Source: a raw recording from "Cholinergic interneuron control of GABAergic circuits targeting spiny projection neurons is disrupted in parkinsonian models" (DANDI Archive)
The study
The authors ask how striatal cholinergic interneurons, which release acetylcholine, influence GABAergic circuits onto spiny projection neurons, comparing brain slices from healthy mice and Parkinson's disease models.

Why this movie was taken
It is one of many repeated trials in control and model mice, collected to measure electrically evoked acetylcholine release. This is a control male C57BL/6 mouse (mouse 1, slice 2, field 1, trial 1); no drug is named for this trial. A 280 µm sagittal slice of striatum was imaged by two-photon microscopy (920 nm) with GRAB-ACh3.0, a membrane sensor that brightens when it binds extracellular acetylcholine. Left: fluorescence, fixed contrast. Right: dF/F against the 3 s before the pulse, from -20% (black) to +150% (white). The scanned disc is 50 µm across (0.13 µm pixels, enlarged 3x); corners and central dot are unscanned. The clip has 240 frames over 0-12.28 s, about 0.05 s apart. A single electrical pulse is logged at 4.95 s, from a bipolar electrode outside the field. Frames are smoothed in time (1-2-1 over 3 frames) and space, so onset and fine detail are blurred; fine flicker is photon noise. Motion and bleaching are uncorrected. Nobody chose this recording for what it shows; it may be uneventful.

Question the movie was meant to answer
Does sensor fluorescence change around the pulse and, if so, when, where and for how long?

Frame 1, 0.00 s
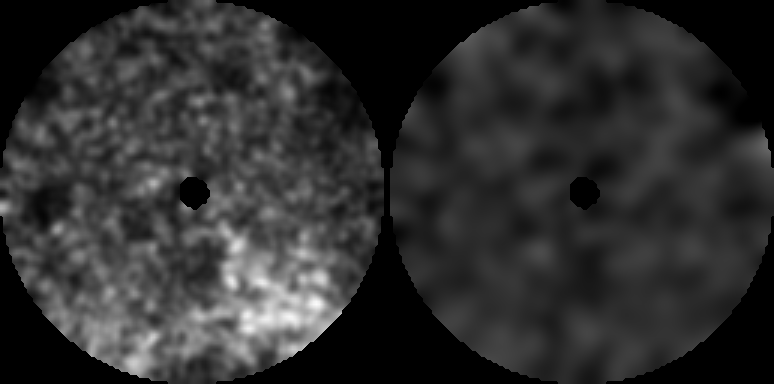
Striatal neuropil is resting before stimulation, with its acetylcholine supplied mainly by cholinergic interneurons. These are a small minority of striatal neurons, but their axons branch so densely that a 50 µm field should contain many release sites even with no cholinergic soma in it. In slices these cells pace spontaneously at about 2-10 Hz (PMC6587740), and acetylcholinesterase clears each release quickly, so some ambient transmitter is likely. Muscarinic receptors and nicotinic receptors, the latter on dopamine axons and certain GABAergic interneurons, carry the signal toward spiny projection neurons.

GRAB-ACh3.0, built on a muscarinic receptor scaffold, reports acetylcholine reaching the membranes that express it. Its resting fluorescence is a mottled mesh, as expected of fine processes, with one brighter sector that probably holds more sensor-bearing membrane rather than more acetylcholine, since dF/F does not stand out there. Small dim gaps may be somata or axon bundles.

The coming pulse should depolarise cholinergic axons directly, and may also recruit interneurons through other inputs. For now dF/F is patchy but sits about 9% above the pre-pulse reference across the whole field, with no coherent release site. So even an offset, also present at the start of most other control recordings, suits sensor that has not yet bleached better than local release. A brighter spot at the margin is indistinguishable from photon noise in one frame.

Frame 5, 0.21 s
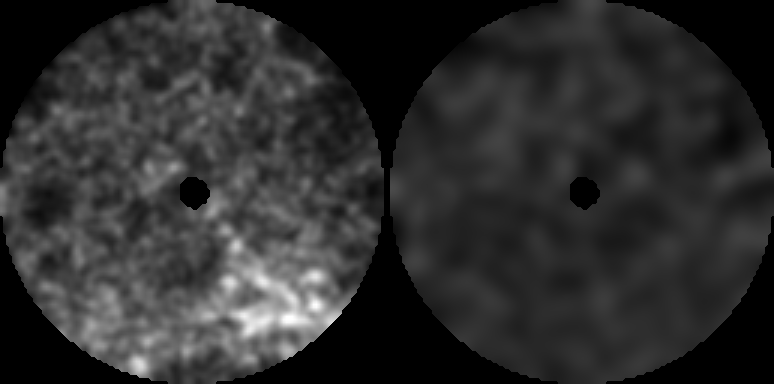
The striatal neuropil stays at rest, and no acetylcholine release event can be resolved over these 0.2 s. GRAB-ACh3.0 dF/F is still about 8% above its pre-pulse reference but has slipped by about one percentage point across the whole field, which is what early sensor bleaching would do; a small fall in ambient acetylcholine would look the same. Its faint patches shift from frame to frame without growing or spreading. The brighter spot at the margin fades within about 0.1 s and nothing spreads from it, which favours photon noise, although a very brief local release cannot be excluded.

This does not mean the cholinergic axons are silent. In slices these interneurons pace at roughly 2-10 Hz (PMC6587740), so so short a window might contain few spikes or none from any one cell. Scattered release, quickly hydrolysed by acetylcholinesterase, would probably be buried in this noise.

The bright sector and the larger dim gaps hold their places, supporting fixed differences in sensor-bearing membrane.

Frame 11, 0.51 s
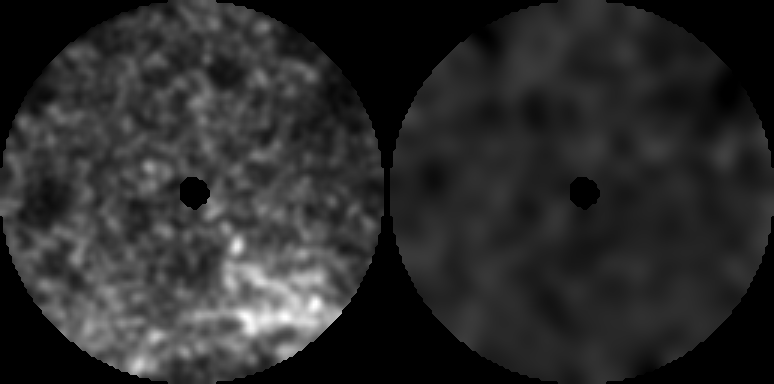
The striatal neuropil remains at rest: over these 0.3 s no acetylcholine release rises above the noise. What does change is the whole field's GRAB-ACh3.0 signal, which falls by about three percentage points, to 4-5% above its pre-pulse reference. It falls in bright and dim neuropil alike, as bleaching of the most exposed sensor would; falling ambient acetylcholine is possible but nothing here separates the two. The strongest local fluctuations lie toward the dim margin, where patches brighten and darken within a frame or two without spreading. Sparse sensor there gives few photons, so the same counting noise becomes a larger dF/F swing, and this probably explains the patches better than local release does.

Half a second has now passed, long enough that some cholinergic axons crossing the field have probably fired at the spontaneous rates known from other slices. A synchronous volley should lift the sensor across much of the field together, and none does. Asynchronous firing, with acetylcholinesterase clearing each small release, would be hidden, and so would silent axons; the movie cannot separate them yet.

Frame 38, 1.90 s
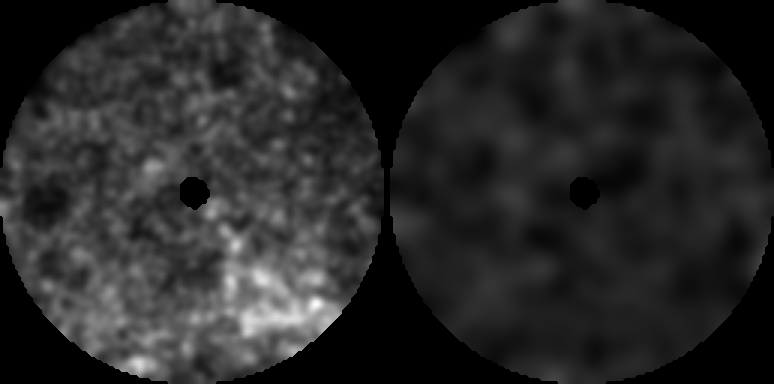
The striatal neuropil stays at rest for another 1.4 s, with no sign of synchronous acetylcholine release. GRAB-ACh3.0 dF/F patches rearrange from one view to the next, and none persists or expands. In other slice work this sensor's response to a release lasts hundreds of milliseconds, longer than the transmitter itself, so a sizeable release should have carried across neighbouring views. That strengthens the photon-noise reading and argues against a large spontaneous volley. Small, uncoordinated releases, quickly hydrolysed by acetylcholinesterase, would still go undetected.

Sensor fluorescence keeps sagging across the whole field, including the bright sector: dF/F drops from about 4-5% to 1-2% above its reference, well beyond the flicker of the field average. The fall is smooth and slowing, with no stimulus to explain it, so bleaching is the likelier cause; a small fall in ambient acetylcholine cannot be separated from it. The bright sector and dim gaps keep their positions, so the same membranes remain in focus as the tissue reaches the 3 s period that defines its baseline.

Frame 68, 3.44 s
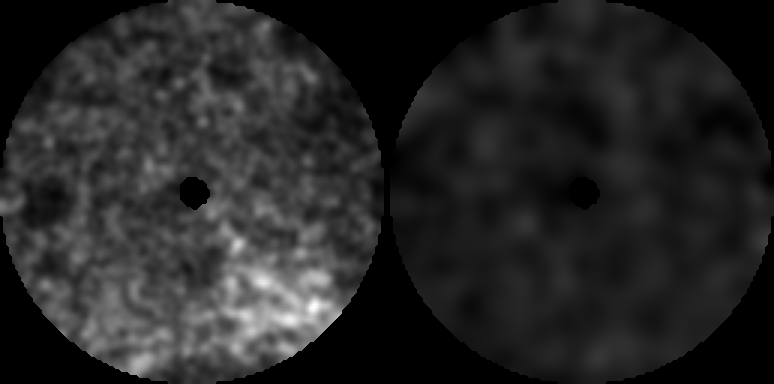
The striatal neuropil remains at rest, and no acetylcholine release rises above the noise in the first half of the baseline period. GRAB-ACh3.0 dF/F patches fail to hold a place between views a quarter of a second apart. Any evoked rise will therefore be judged against a stretch free of spontaneous volleys rather than the tail of one. Tonic acetylcholine, balanced between interneuron firing and acetylcholinesterase, could still be present and hidden in that baseline.

The fluorescence sag continues, though more slowly: the field average falls by roughly two percentage points and crosses zero near 3 s. A steady, slowing loss over the whole field fits bleaching, and it means the reference for the coming response is itself drifting slightly downward.

The rounded sensor-poor gap near one margin persists throughout, so it is real structure. At about an eighth of the field's width, roughly 6 µm, it is small for a whole spiny neuron soma, typically 10-15 µm. A grazed soma, axon bundle, thick dendrite or capillary is more likely, though nothing here identifies it.

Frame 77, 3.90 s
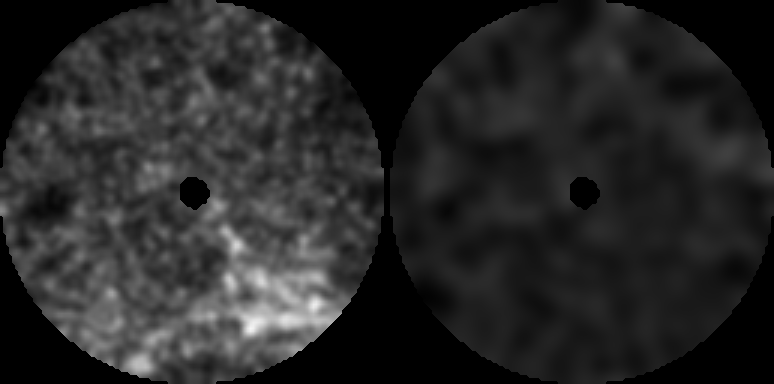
The striatal neuropil is still at rest about a second before the pulse, and no acetylcholine release stands out over this half second. GRAB-ACh3.0 dF/F stays near baseline. Faintly raised patches recur along the sensor-poor margin from about 3.70 s, but they shift and change shape, and they are no stronger than flicker elsewhere. A weak local release there cannot be excluded, but low photon counts or slight tissue movement explain the patches more simply.

Within the bright sector, the sensor-bearing membrane now looks more strand-like, and a short chain of bright points still leads from it toward the field centre. These could be neurites or bundled processes. The strands sharpen without a matching dF/F rise, so a small focus shift or noise is likelier than acetylcholine binding. The cholinergic axons therefore still show no synchronous volley, though scattered firing could continue beneath the detection limit.

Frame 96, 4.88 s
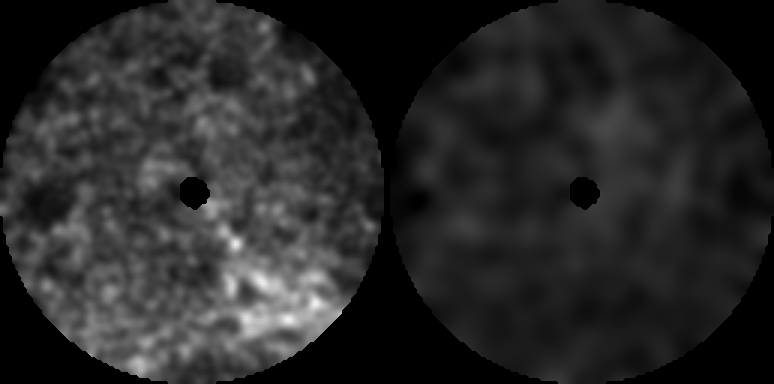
From 3.90 to about 4.8 s the striatal neuropil stays at rest, and no acetylcholine release rises above the noise; if anything, sensor signal dips by one to two percentage points around 4.7 s. GRAB-ACh3.0 patches do not last from one view to the next, so the cholinergic axons enter stimulation without a visible spontaneous volley.

At 4.88 s, however, the sensor has probably begun to respond. The field average steps up by about three percentage points from the previous view, more than twice any earlier upward swing of the last few seconds, and the lift is strongest between the field centre and the sensor-poor gap in the upper half, where it also exceeds the earlier fluctuations. It need not be release before the pulse: smoothing mixes in the following frame, whose scan may include the pulse, so the earliest evoked binding can leak backwards. Persistence and growth in the next frames would confirm that; fading would favour noise.

The strands in the bright sector blur and sharpen between views while staying in place, which weakens the focus-shift idea and favours photon noise over fixed processes.

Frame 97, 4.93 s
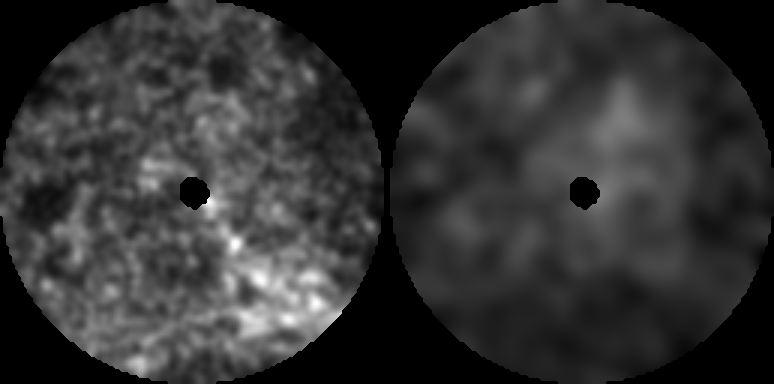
The cholinergic axons have probably released acetylcholine in response to the pulse. GRAB-ACh3.0 dF/F rises by about 16 percentage points on average over the field, most strongly in the area that was raised at 4.88 s, between the centre and the upper sensor-poor gap. That growth in place confirms that evoked binding leaked backwards through the smoothing at 4.88 s. The label precedes the logged pulse by about 0.02 s, but the blended scans can include it, so this is not evidence of earlier release.

The pulse probably fires cholinergic axons directly, and calcium entry then drives vesicle fusion within milliseconds. The neuropil near the centre is up by over 30 points and the outer rim by less than 10, but the same centre-to-rim order appears at this moment in other control fields, so it probably reflects when a spiral scan samples each ring rather than where release starts. Within that pattern the response is lopsided: the bright sector has risen by about 10 points and the lower margin hardly at all, so abundant sensor alone does not set the response. Uneven release sites could explain this, and the next frames should show whether it persists.

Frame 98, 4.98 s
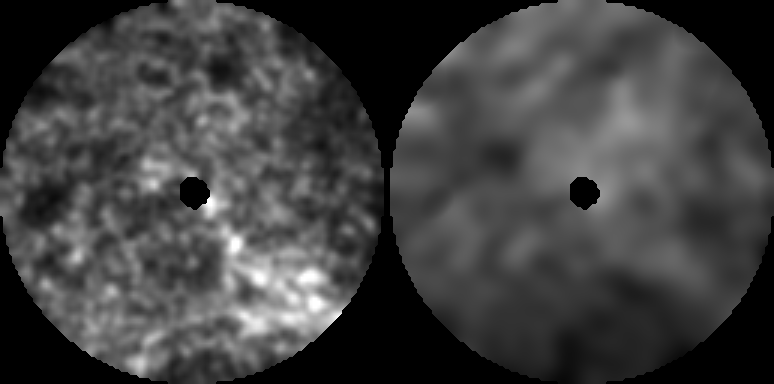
Acetylcholine release now looks nearly field-wide: GRAB-ACh3.0 dF/F has climbed by about 32 percentage points on average, with the upper and lateral neuropil joining the centre. The earliest area strengthens in place, which confirms an evoked response rather than noise. The rim catching up should not be read as transmitter spreading outward, because other control fields fill in from centre to rim on the same schedule, as a spiral scan would make them do. In about 50 ms, with acetylcholinesterase active, acetylcholine would probably diffuse only several micrometres, too little for one site to supply this disc. Many release sites along cholinergic axons firing nearly together fit better, though scan order and smoothing hide their sequence.

The lower margin is the exception, up by only a few points. A ring-like scan delay explains this one-sided gap poorly, and fewer recruited release sites there are possible. The bright sector is no longer silent: it has risen by about 20 points, most in its inner part toward the centre. The peak has not clearly been reached.

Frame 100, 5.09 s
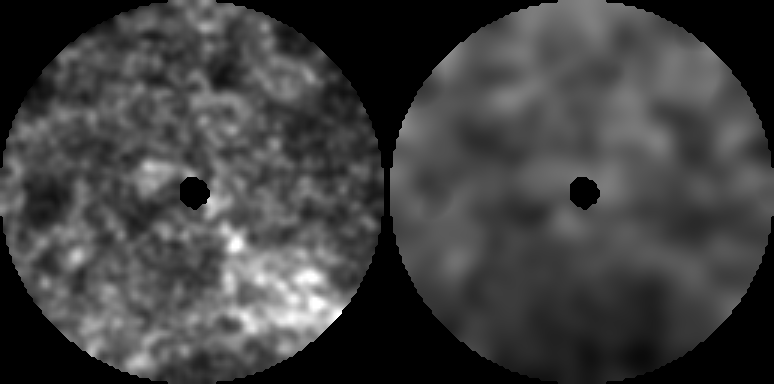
The acetylcholine response has passed its peak by about 0.14 s after the pulse. GRAB-ACh3.0 dF/F was highest at 5.04 s, about 36 percentage points up over the field, and has already lost four to five of them, several times the flicker of the field average. The fall is shared by the early-responding area above the centre, the upper margin and both lateral sides, so there is no plateau and no outward spread.

A single pulse probably releases transmitter for only milliseconds, and acetylcholinesterase should already be removing much of it. The immediate turn from rise to fall fits one brief release, with clearance and unbinding from the sensor taking over at once, though a weak later phase from recruited interneurons cannot be excluded.

The lower margin has risen by only about 8 points against more than 45 in the upper neuropil, so "field-wide" overstated the response. The weakness grades downward across the field: the bright sector's inner part responds as strongly as dimmer neuropil beside it, and only its outer part is weak. Brightness itself therefore does not explain the difference. Fewer recruited release sites, or unresponsive fluorescence confined to the lower margin, remain possible, and diffusion from the stronger region has not evened it out.

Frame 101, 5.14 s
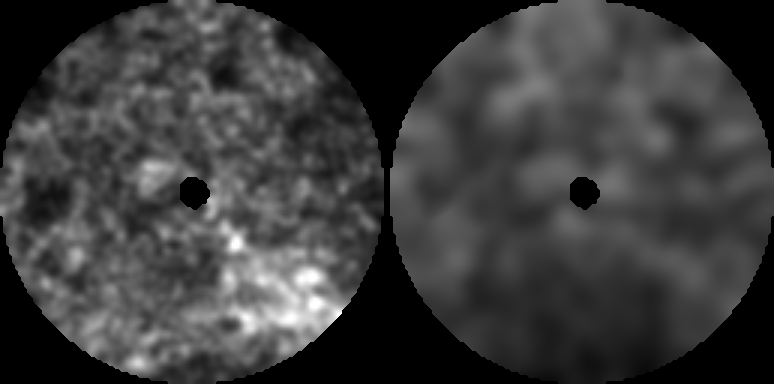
The acetylcholine response keeps declining about 0.19 s after the pulse. GRAB-ACh3.0 dF/F eases across the whole responding neuropil, including the upper margin, and the field average is now about 26 percentage points above its pre-pulse course, nearly three quarters of the 5.04 s peak. The margins fading along with the centre argues against outward spread of acetylcholine. Two successive steps of similar size, each far beyond the flicker of the field average, establish a real decline.

Underneath, acetylcholinesterase is probably lowering free transmitter while the sensor unbinds, so acetylcholine itself may be further along toward rest than this signal; how far, the sensor cannot show. Release after the first volley seems too weak to sustain the signal, and no second rise appears.

Small raised patches beside and above the centre stand out because they have fallen less than their surroundings. They may mark denser release or slower clearance, but smoothing shares scans between neighbouring frames, which makes noise persist too. The lower margin remains weakly responsive.

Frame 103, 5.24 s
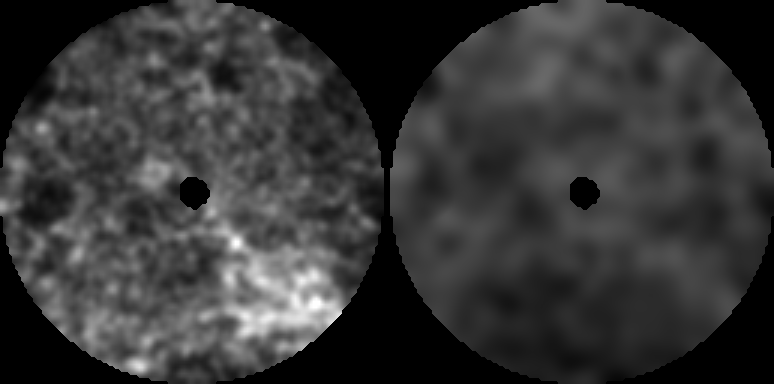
The sensor response goes on declining, about 0.29 s after the pulse: GRAB-ACh3.0 dF/F falls through two successive frames across the central and upper neuropil, and the field average is down to a little over half of its peak, still nearly 20 percentage points above the pre-pulse course. The fall is broad, and no neighbouring region rises as another fades, so acetylcholine clearance and sensor unbinding throughout the neuropil fit better than transmitter moving elsewhere. Unbinding is probably not the only limit: in another control field this same sensor loses half its signal in about 0.15 s, faster than here, and blocking acetylcholinesterase lengthens its decay in striatal slices (PMC13449880). Any continuing release is too weak to replace the bound acetylcholine being lost. The fall cannot reveal whether the interneurons have paused after the volley, because silence and weak asynchronous firing would look alike here.

The small patches around the centre that I suggested might mark denser release have mostly faded into their surroundings, which weakens that idea; one raised area toward the upper margin persists but is dimming. The lower margin changes little, having responded little, so the regional contrast narrows. The bright sector remains in place, giving no sign that large tissue movement caused the decline.

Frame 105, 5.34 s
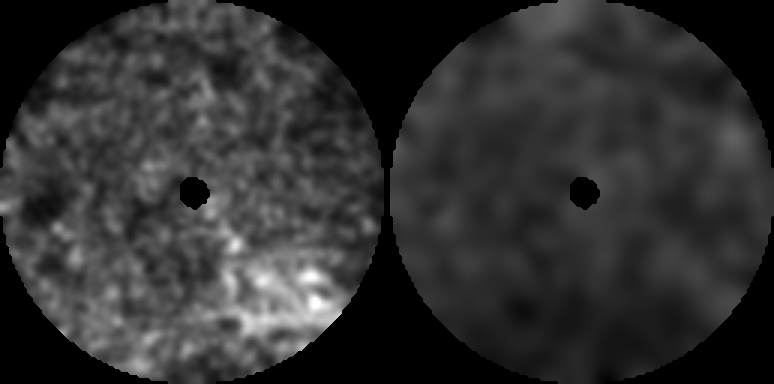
The neuropil is a little under two thirds of the way back to rest about 0.39 s after the pulse, as acetylcholine continues to leave the sensor faster than any new release replaces it. GRAB-ACh3.0 dF/F falls again across the central and upper field, but the field average still stands about 13 percentage points above its pre-pulse course, and fluorescence dims with it. The decline stays smooth and broad, with no second rise, so any later release from recruited interneurons is too weak to see. Because the sensor probably lags the transmitter, free acetylcholine may be closer to rest than this signal. Muscarinic signalling in spiny projection neurons could outlast both, but this sensor cannot show it.

The raised area toward the upper margin has faded further. A small patch at the sensor-poor lateral margin stands out at 5.29 and 5.34 s, but smoothing shares scans between those frames, so photon noise is likelier than prolonged local release. The lower margin is already back at baseline while the upper neuropil remains clearly raised, so the regional difference has narrowed rather than disappeared.

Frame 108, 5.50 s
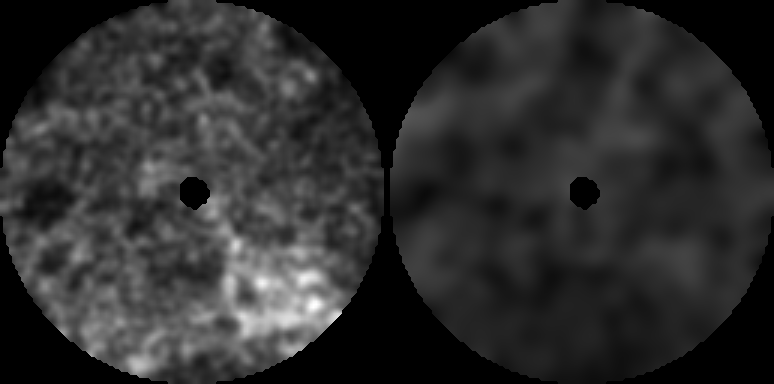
The neuropil is still returning to rest about 0.55 s after the pulse, with about three quarters of the peak sensor response gone. GRAB-ACh3.0 dF/F slips further in the central and upper neuropil, in smaller steps than between about 5.14 and 5.34 s. Such slowing is expected of an exponential decline, as fewer bound sensors remain to release their ligand and less transmitter remains to be cleared. What is left, about 9 percentage points over the field, is easily lost among local patches but is many times the flicker of the field average, so bound acetylcholine is still present.

The patch at the sensor-poor lateral margin lingers through 5.39 s, then fades without spreading. One noisy scan shared by smoothing could produce most of that, though a weak local release is not excluded. The faint patch above the centre at 5.45 and 5.50 s carries the same doubt. No field-wide second rise appears, so the cholinergic axons show no detectable synchronous rebound so far.

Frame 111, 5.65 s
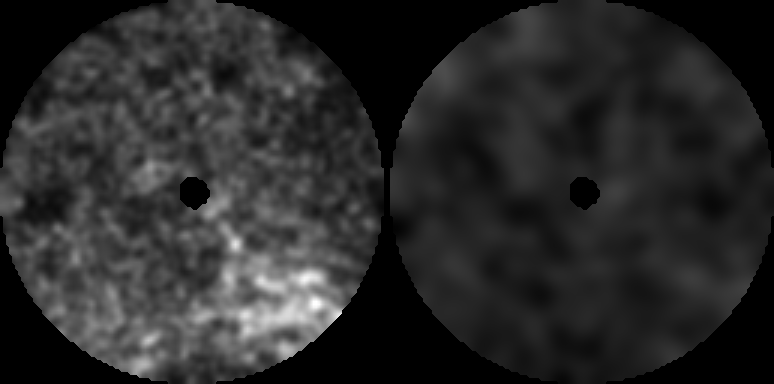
The neuropil is nearly back at rest about 0.7 s after the pulse, but the tail of the response is still draining away. GRAB-ACh3.0 dF/F has fallen by about another 4 percentage points since 5.50 s, leaving some 5 points over the field, roughly a seventh of the peak. No single patch makes this obvious; it shows because the upper and central neuropil remain raised together while the lower margin, which barely responded, is flat. The visible response has therefore lasted at least 0.7 s, longer than the free acetylcholine pulse if the sensor lags it.

No field-wide undershoot appears either. In other work, cholinergic interneurons can pause after a synchronous volley, and a pause that removed measurable ambient acetylcholine should pull dF/F below its resting course. Its absence does not rule out a pause, because low tonic levels may barely register with this sensor and the tail of the response could mask a small dip.

The faint patch above the centre has dispersed, favouring noise over local release. A dip beside the centre at 5.55–5.60 s partly refills by 5.65 s, and a weak patch at the upper lateral margin is no more convincing.

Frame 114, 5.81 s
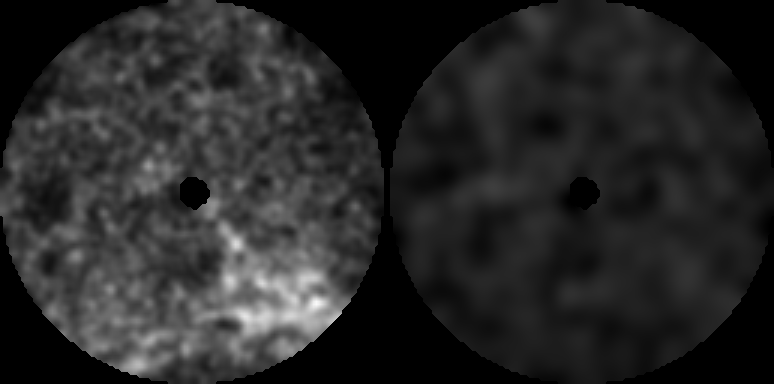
The neuropil reaches the end of its response by about 0.86 s after the pulse: the last 2-3 percentage points of raised GRAB-ACh3.0 dF/F are fading, and no new acetylcholine release rises above the noise. The evoked signal thus took most of a second to disappear. Against this nearly flat field, raised and dipped patches rearrange. The weak patch at the upper lateral margin fades by 5.75 s without spreading, which favours noise. A faint streak lateral to the centre at 5.75 and 5.81 s is equally weak, and those frames share scans.

The cholinergic axons therefore show no detectable second volley. In other work, the pause after a synchronous volley can last about 200 ms and end in rebound firing (PMC5670143), so a strong, synchronised rebound might have appeared by now. Muscarinic M2/M4 autoreceptors, which restrain release from these axons (PMC6587740), could be keeping later release small, but scattered firing, continued silence and restrained release would all look alike here. The bright sector and the larger sensor-poor gaps hold their places, so a large focus shift is unlikely to be hiding a response.

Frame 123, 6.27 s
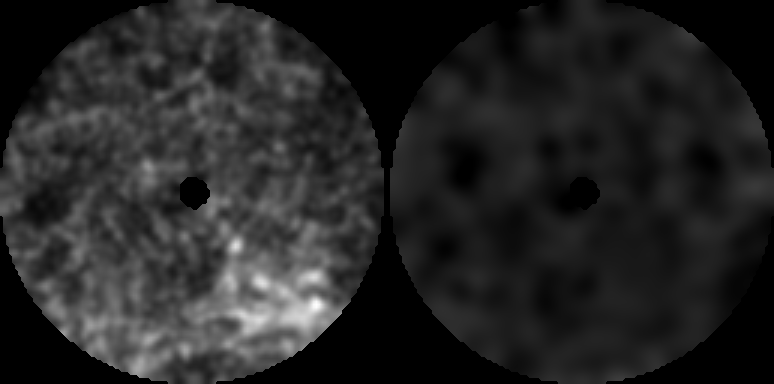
The neuropil comes fully to rest over this interval, to about 1.3 s after the pulse, with no second acetylcholine release rising above the noise. The last trace of the evoked GRAB-ACh3.0 signal drops into the flicker by about 5.9-6.0 s, and the field average then rejoins the slow downward drift it followed before the pulse. Patches keep rearranging: the faint streak lateral to the centre is gone by 5.96 s, and a weak spot nearby at 6.11 and 6.17 s, which share scans, does not last. Both fit photon noise better than local release.

Several small dips stand out at 6.27 s, on both sides of the centre. Because they are scattered and were not building in the preceding views, they are poor evidence for a fall in ambient acetylcholine, which should lower dF/F more broadly.

The quiet now extends beyond the roughly 200 ms pauses described in behaving animals (PMC5670143), which makes a large rebound after so short a pause less likely; in slices, silence after a burst can last longer (PMC6587740). The cholinergic axons may have resumed scattered firing, with acetylcholinesterase keeping each small release below detection, but the sensor cannot separate that from silence.

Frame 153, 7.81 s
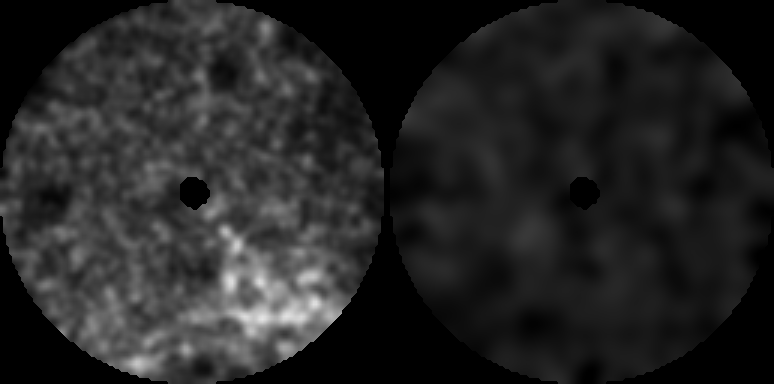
The neuropil stays at rest to about 2.9 s after the pulse, with no second synchronous acetylcholine release. GRAB-ACh3.0 dF/F lies about 3% below its pre-pulse reference, and its raised patches disperse between views a quarter of a second apart. The evoked response took most of a second to fade, so another volley of that size should have appeared in several of these views. Smaller or more local releases could still have been missed.

Dips recur in the sensor-poor upper lateral neuropil at 6.27, 6.78 and 7.30 s, but they shift position and partly refill in between. Low photon counts explain them better than repeated local falls in acetylcholine. The small overall deficit is real, but it lies on the same slow decline that was under way before the pulse, so continued bleaching explains it without an interneuron pause. Silences of several seconds are described in slices after bursts (PMC6587740), so a pause is not excluded; it simply is not needed.

The bright sector and its chain of points stay in place, so the same membranes are probably still in focus. Scattered firing of the cholinergic axons remains possible below detection.

